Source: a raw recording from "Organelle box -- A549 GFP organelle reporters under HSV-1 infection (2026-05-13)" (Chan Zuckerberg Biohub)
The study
Live A549 human lung adenocarcinoma cells, each well carrying one GFP-tagged organelle marker, are filmed either uninfected or infected with mCherry-tagged herpes simplex virus 1 (HSV-1) at MOI 3. The collection pairs organelle, label-free, virus and DNA images across several markers.

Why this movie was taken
It is one of nine uninfected control fields (well D3) for the COG8 marker, for comparison with infected fields from well C3. Four panels show one field. Top left: GFP-tagged COG8, a Golgi apparatus marker, as a maximum projection that may not span the cells' whole depth. Top right: label-free phase reconstructed from brightfield, one plane. Bottom left: the virus's mCherry channel, one plane; no virus was added here. Bottom right: Hoechst (DNA), one plane. Spinning-disk confocal, 0.352 µm per pixel. There are 8 frames, at 0, 3, 6, 9, 12, 15, 18 and 21 h after virus was added to the infected wells; cells can move, divide or detach unseen between frames. Contrast is fixed, with gamma 0.7 on fluorescence; the brightest parts can saturate. Bleaching, drift and focus are uncorrected. Fields of one well may overlap and are not independent replicates. The field was not chosen for what it shows.

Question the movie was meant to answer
Without virus, what do the COG8 signal, the nuclei and the cell layer look like over 21 h, and does anything change?

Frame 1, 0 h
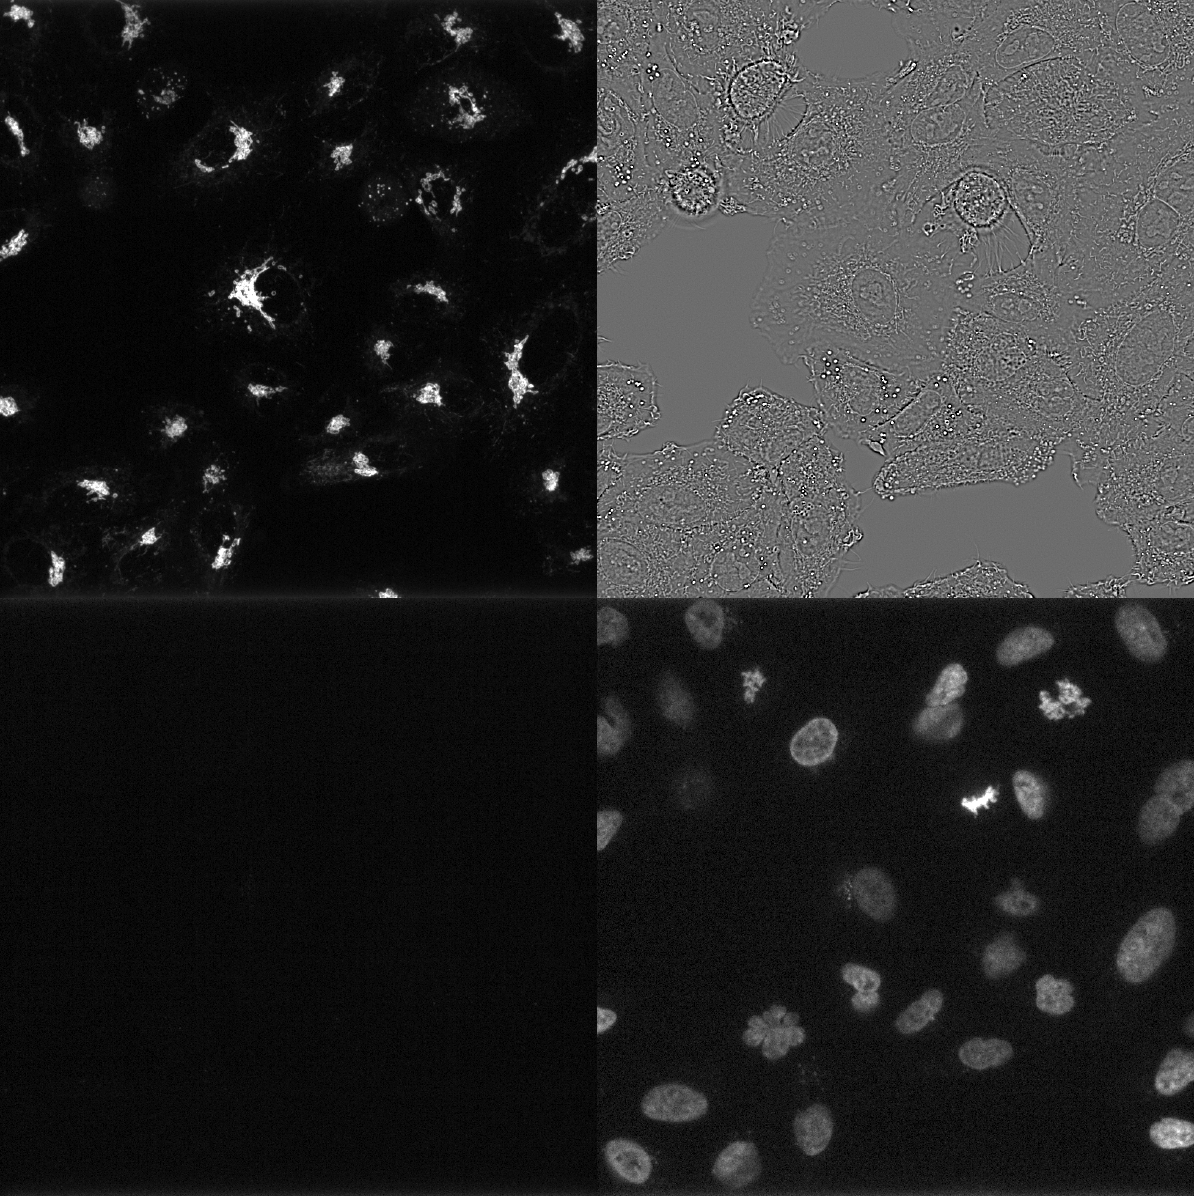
These A549 lung epithelial cells each run a secretory pathway through the Golgi. COG8 is a subunit of the COG complex, which in other work guides retrograde vesicles that recycle enzymes within the Golgi [PMC6771879], so the GFP tag marks the Golgi's position and shape. HSV-1 is known to fragment and disperse the Golgi [PMC5572415]. This uninfected well asks how much the organelle, nuclei and cell layer change without virus, and the mCherry channel is accordingly blank.

Most cells are in interphase, with COG8 gathered into one compact or crescent-shaped ribbon against the nucleus, where microtubules normally collect Golgi membranes near the centrosome. Larger, spread cells carry longer ribbons that curve around the nucleus. Two rounded cells, tethered by thin retraction fibres, hold condensed chromosomes, while their COG8 is reduced to faint scattered puncta, as expected when the Golgi disassembles for mitosis. A still-flat cell at the upper right has bright, clumped chromosomes and COG8 loosened into a ring of pieces, so it is probably just entering mitosis. Another rounded cell has weak COG8 and dim DNA; it could be dividing out of plane or dying.

Several flat cells have lobed nuclei, one shaped like a flower, yet keep a gathered Golgi, which suggests interphase cells whose nuclei re-formed abnormally after an earlier division. The layer is proliferating but not confluent, leaving about 14% of the field bare for cells to spread into.

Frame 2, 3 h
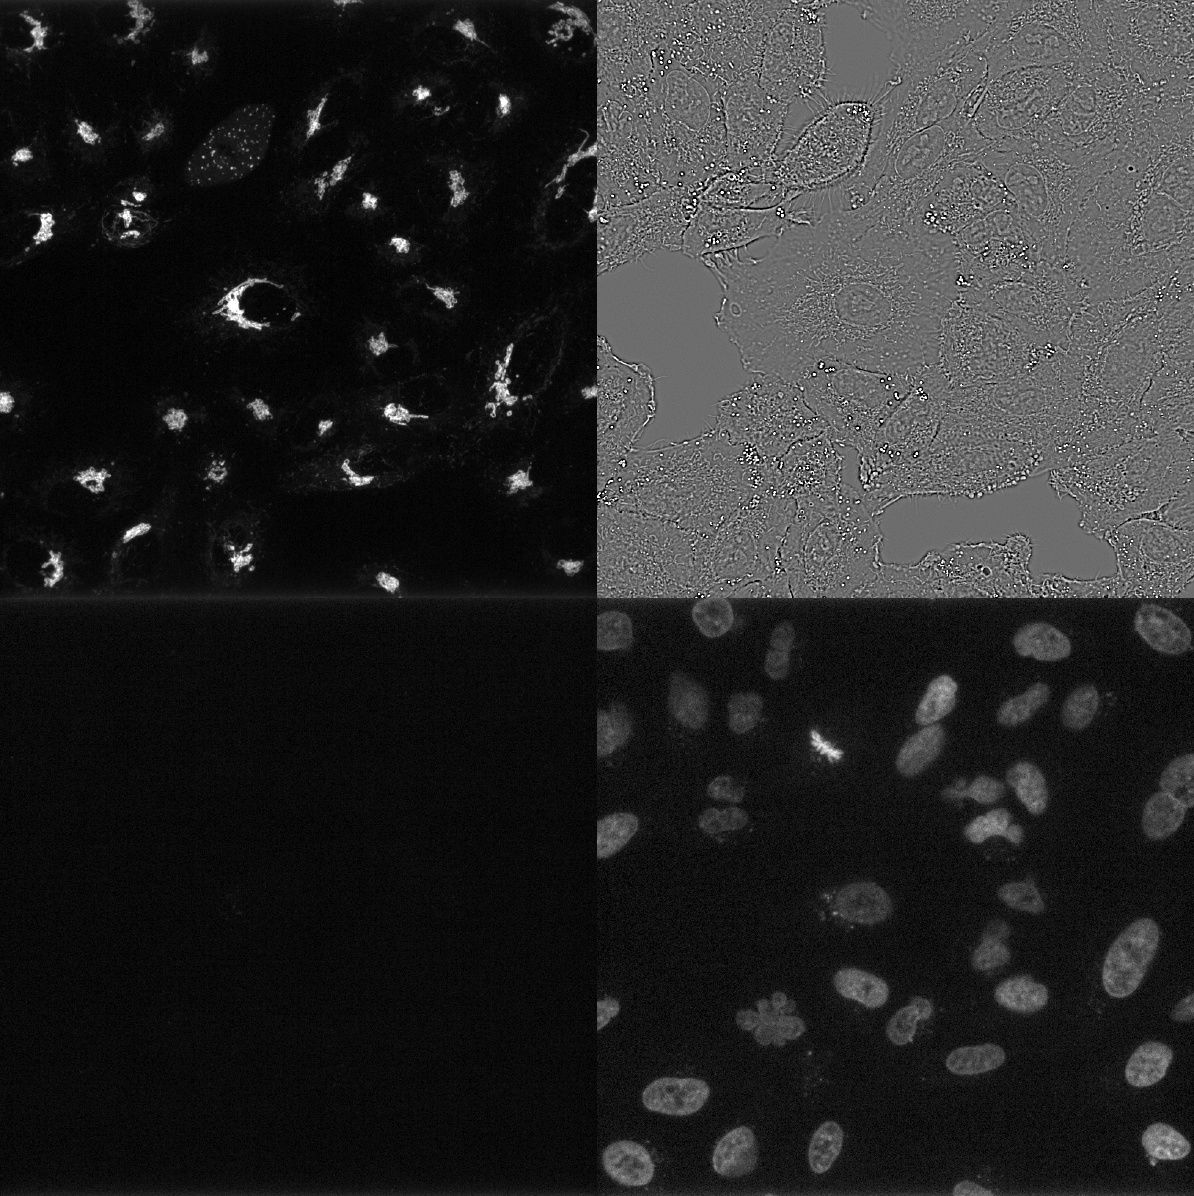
The layer is cycling and spreading normally. All three rounded cells appear to have finished mitosis, each replaced by a close pair of nuclei, and the flat cell with clumped chromosomes has likewise given two. The rounded cell with dim DNA was therefore probably dividing out of plane rather than dying. In the other three pairs COG8 has gathered again beside each nucleus, so Golgi reassembly can take less than one 3 h gap, presumably as mitotic kinases switch off and microtubules re-collect the membranes. The pair from the dim cell lags: its COG8 is still in several separate pieces, with strands arching around one newly formed daughter nucleus. Some daughters already have lobed nuclei, supporting abnormal re-formation after division.

A cell that had a crescent ribbon at 0 h has entered mitosis: its chromosomes form a metaphase-like plate and its COG8 is in scattered puncta over a cytoplasmic haze.

The dimmer flower-shaped nucleus persists, consistent with interphase.

Cells have spread into the gaps, roughly halving the bare area, and the mCherry channel stays blank.

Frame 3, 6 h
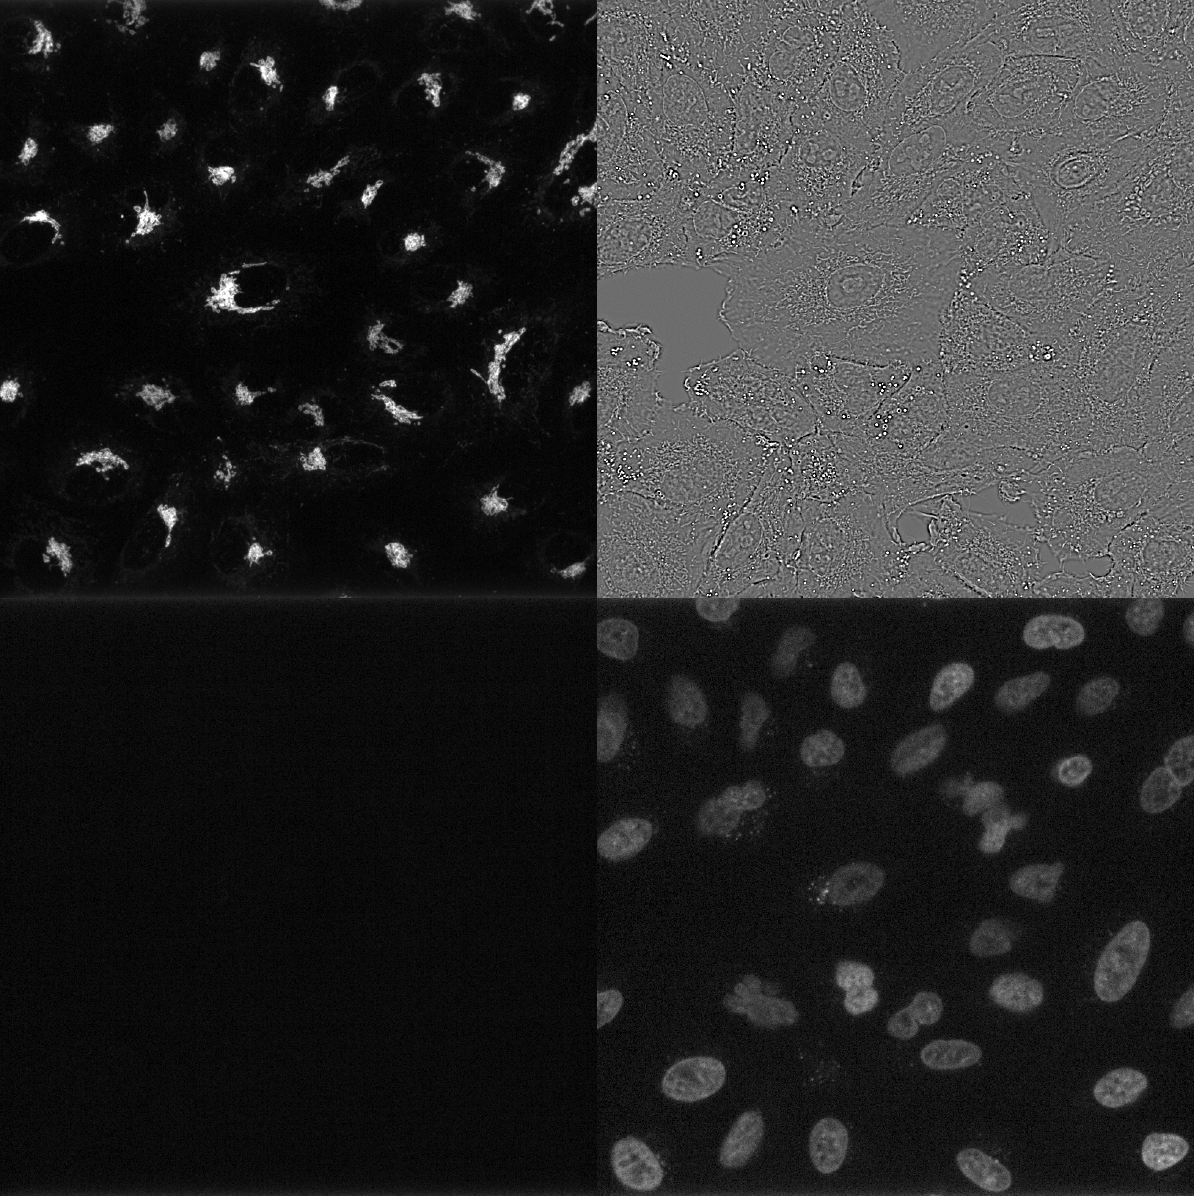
The cell in metaphase at 3 h has completed division. Two smooth nuclei now lie near its former position, each with its own compact COG8-labelled Golgi, so this second example also bounds exit from mitosis and Golgi reassembly within one 3 h gap. The arching COG8 strands around the earlier daughter have gathered into one dense cluster beside two touching, lobed nuclei. The pair could be overlapping sisters or one binucleate cell.

Interphase Golgis keep remodelling without dispersing: the large central cell retains its crescent, with more membrane massed at one side of the nucleus.

One nucleus below the central cell has gone from a smooth oval to lobed with no sign of division, and the flower-shaped nucleus has partly changed shape. Interphase remodelling may therefore cause some lobing, weakening my emphasis on faulty post-mitotic re-formation. Another nucleus looks smaller and rim-bright, possibly early prophase or stress; its Golgi is still intact.

Spreading cells have closed the upper gap and narrowed the others, while the mCherry channel remains blank.

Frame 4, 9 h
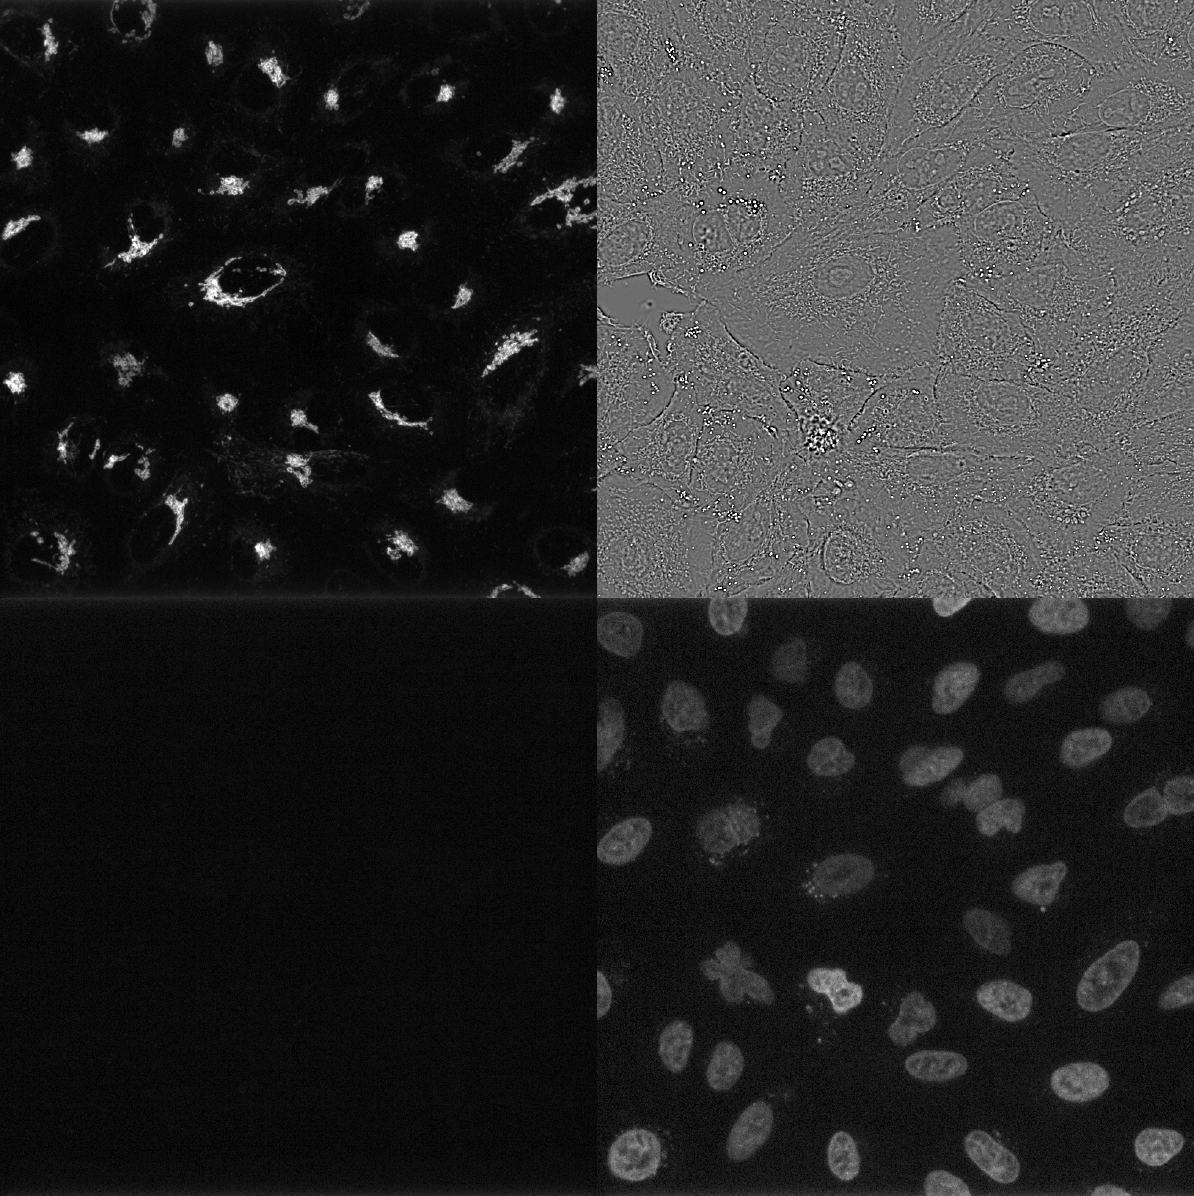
The layer is still cycling and is nearly confluent. In the lower left, a large oval nucleus has been replaced by two smaller smooth ones, so a cell has probably divided within this gap. COG8 beside these daughters lies in several separate pieces rather than one cluster, probably because the Golgi is still reassembling.

One cell has been lost from its place. A flat, granular cell below and to the left of the centre had kept a small COG8 cluster at 0, 3 and 6 h, but only Hoechst puncta and no nucleus in the imaged plane. Its cluster has now almost vanished, and a rounded patch of coarse granules lies about 15 µm away beside a lobed nucleus. Probably an anucleate cell, or one whose nucleus was out of plane, has collapsed; debris settling there is an alternative. The lobed neighbour is bright in Hoechst, but its compact Golgi argues against advanced death.

In interphase cells the Golgi is reshaped without dispersing. The large central cell's crescent now extends almost all the way around its nucleus. The small rim-bright nucleus of 6 h is now a larger, smooth oval with an intact, elongated Golgi, so my prophase suggestion loses support. Other nuclei lose notches or change lobes without dividing, consistent with interphase remodelling, though single-plane imaging could exaggerate this.

Spreading cells have closed the lower gaps and left only a sliver at the left; the mCherry channel remains blank.

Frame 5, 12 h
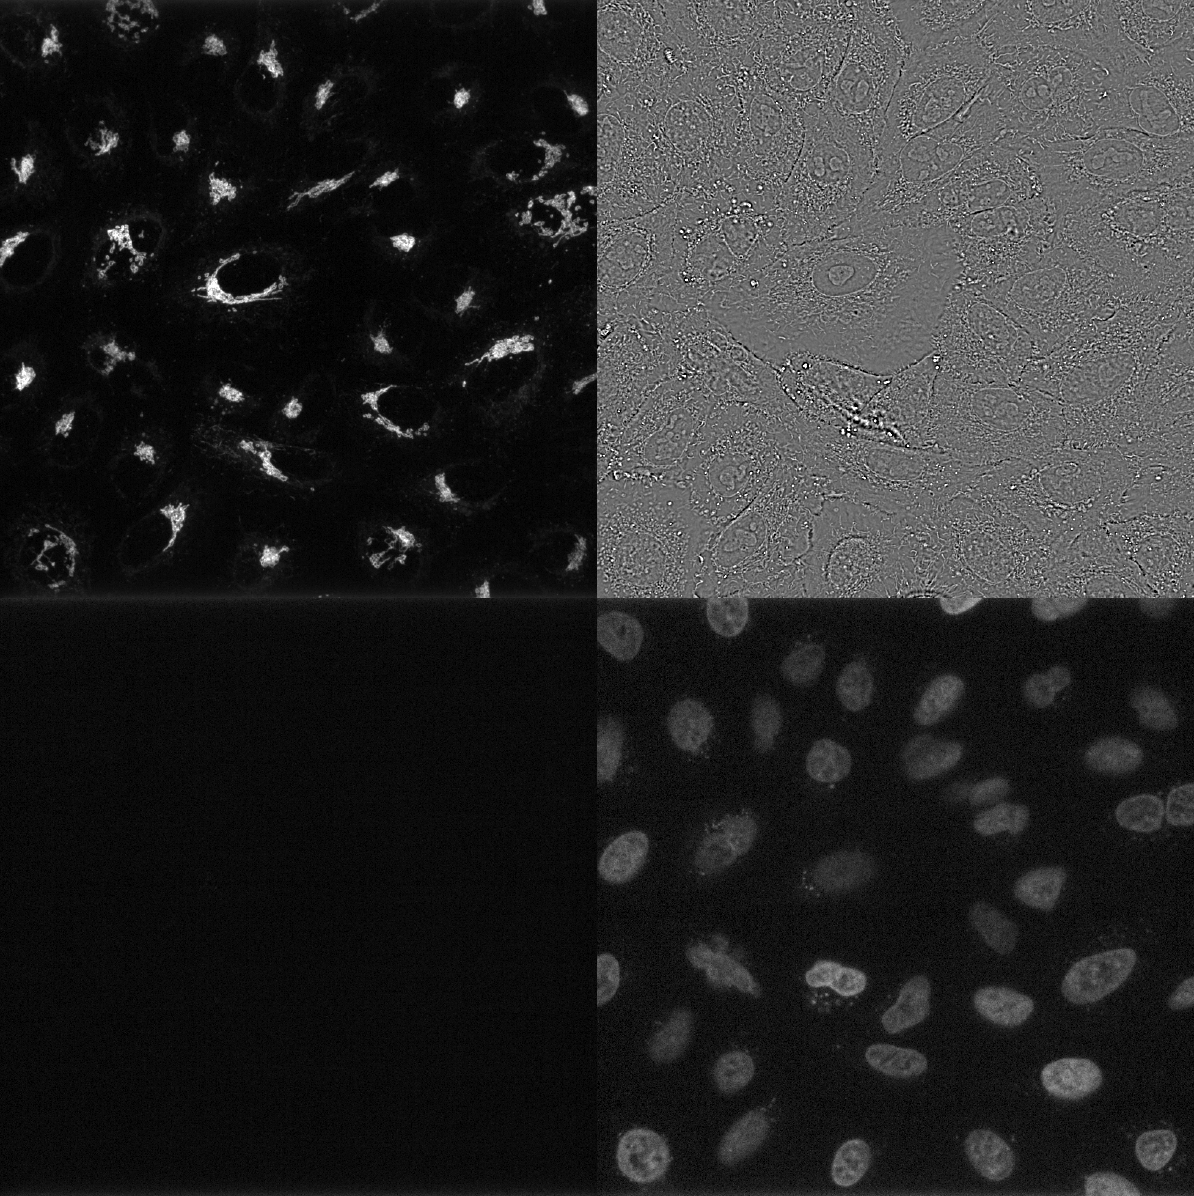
The layer has closed: cells have spread over the last bare gap at the left, and no rounded or condensed-chromosome cell is visible. A mitosis could still have passed between frames.

The two new daughters at lower left have each gathered their separate COG8 pieces into one compact cluster beside the nucleus. This supports the idea that they were still reassembling the Golgi at 9 h, presumably by carrying membranes along microtubules toward the centrosome.

A minority of interphase cells go the other way. Four with single, uncondensed nuclei, at the lower left, lower edge, upper left and top edge, have COG8 loosened into strands or pieces spread around or over the nucleus. In other work the ribbon is unlinked in G2 before mitosis [PMC10941482], so some of these may be preparing to divide. Two large cells with paired nuclei, at the right edge and at left, also show loosened chunks and short strands. In the left one, a faint COG8 haze surrounds both nuclei, which share one Golgi; it is probably a binucleate cell left by the division seen at 3 h, perhaps through failed cytokinesis. Partial Golgi fragmentation therefore occurs without virus, and the mCherry channel stays blank.

The central cell keeps its crescent. The Hoechst-bright cell persists with a compact Golgi, and the granules are now strung out along its border, so it is still not clearly dying.

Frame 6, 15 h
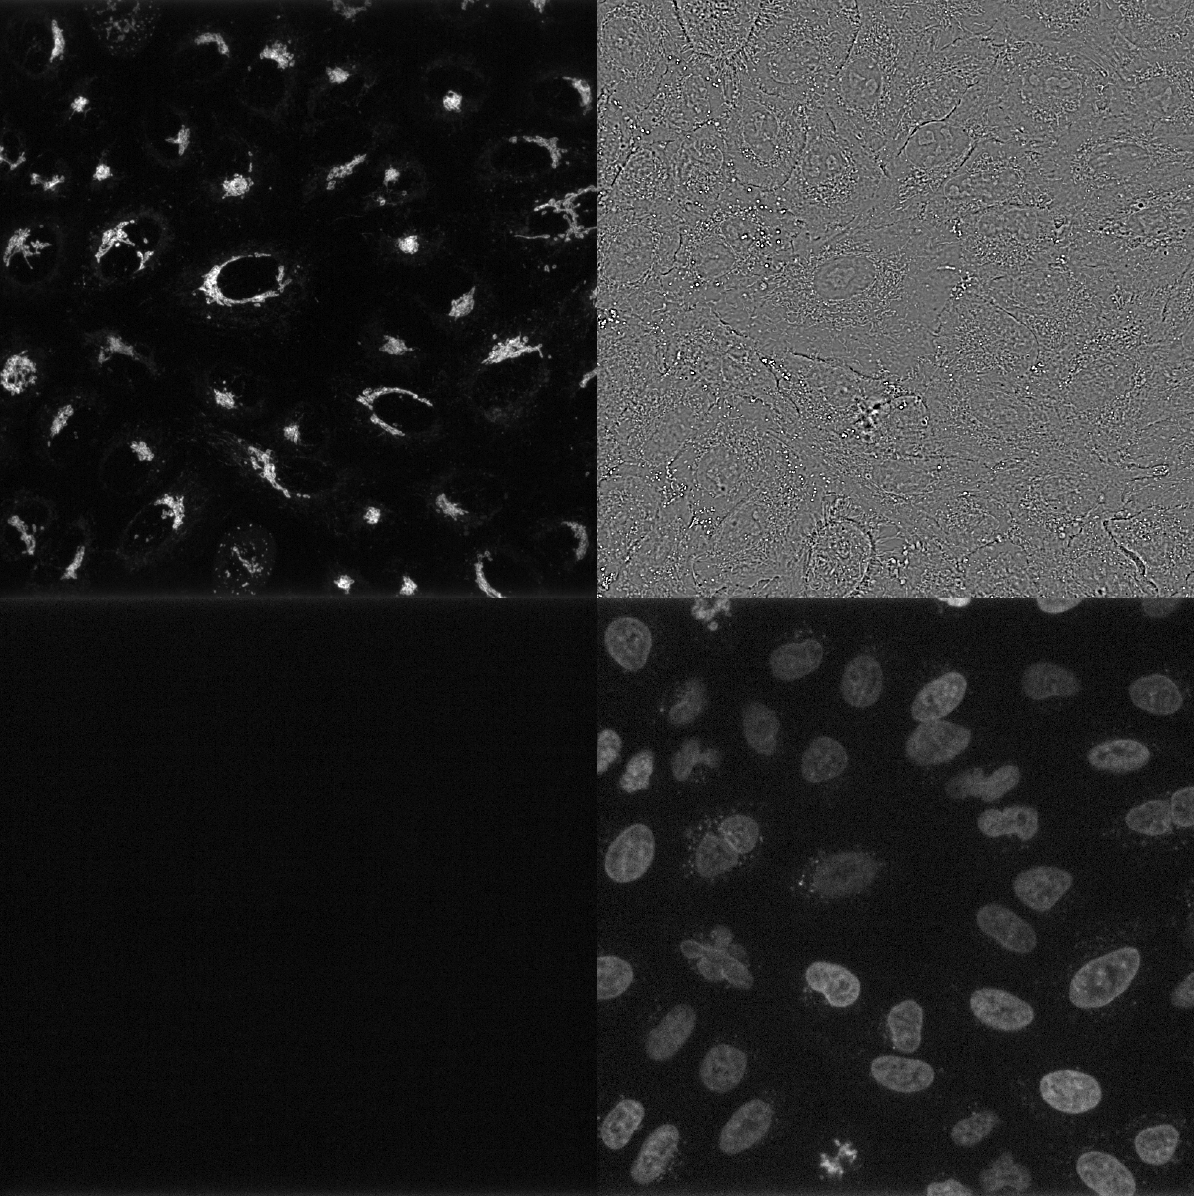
A burst of division follows the Golgi loosening seen at 12 h, which supports G2 ribbon unlinking in some cells. The lower-left cell whose COG8 strands were spread over a large round nucleus has been replaced by two smaller nuclei, each with a gathered Golgi. The loosened cell at the lower edge probably divided too, as did the one at upper left, where two lobed nuclei now lie beside compact Golgis. At the top edge, the cell with fragmented COG8 now has condensed chromosomes and faint puncta.

Loosening is not visible before every division. At the left edge a cell whose COG8 was compact at 12 h has given two small, bright nuclei with COG8 still in pieces. A rounded cell at the bottom, anchored by retraction fibres, looks prometaphase-like: its chromosomes are clumped, and its previously compact COG8 is in puncta with a few residual strands.

Nor does loosening always lead to mitosis: the two large paired-nucleus cells have not divided, and both have re-formed more continuous ribbons. Two more left-edge cells have newly loosened Golgis over single large nuclei, possibly G2.

The Hoechst-bright nucleus is smoother but still nearly twice as bright as the typical nucleus, and its area is about a third larger than at 0 h. With a compact Golgi, that fits replicated DNA better than death. The central crescent persists, and mCherry stays blank.

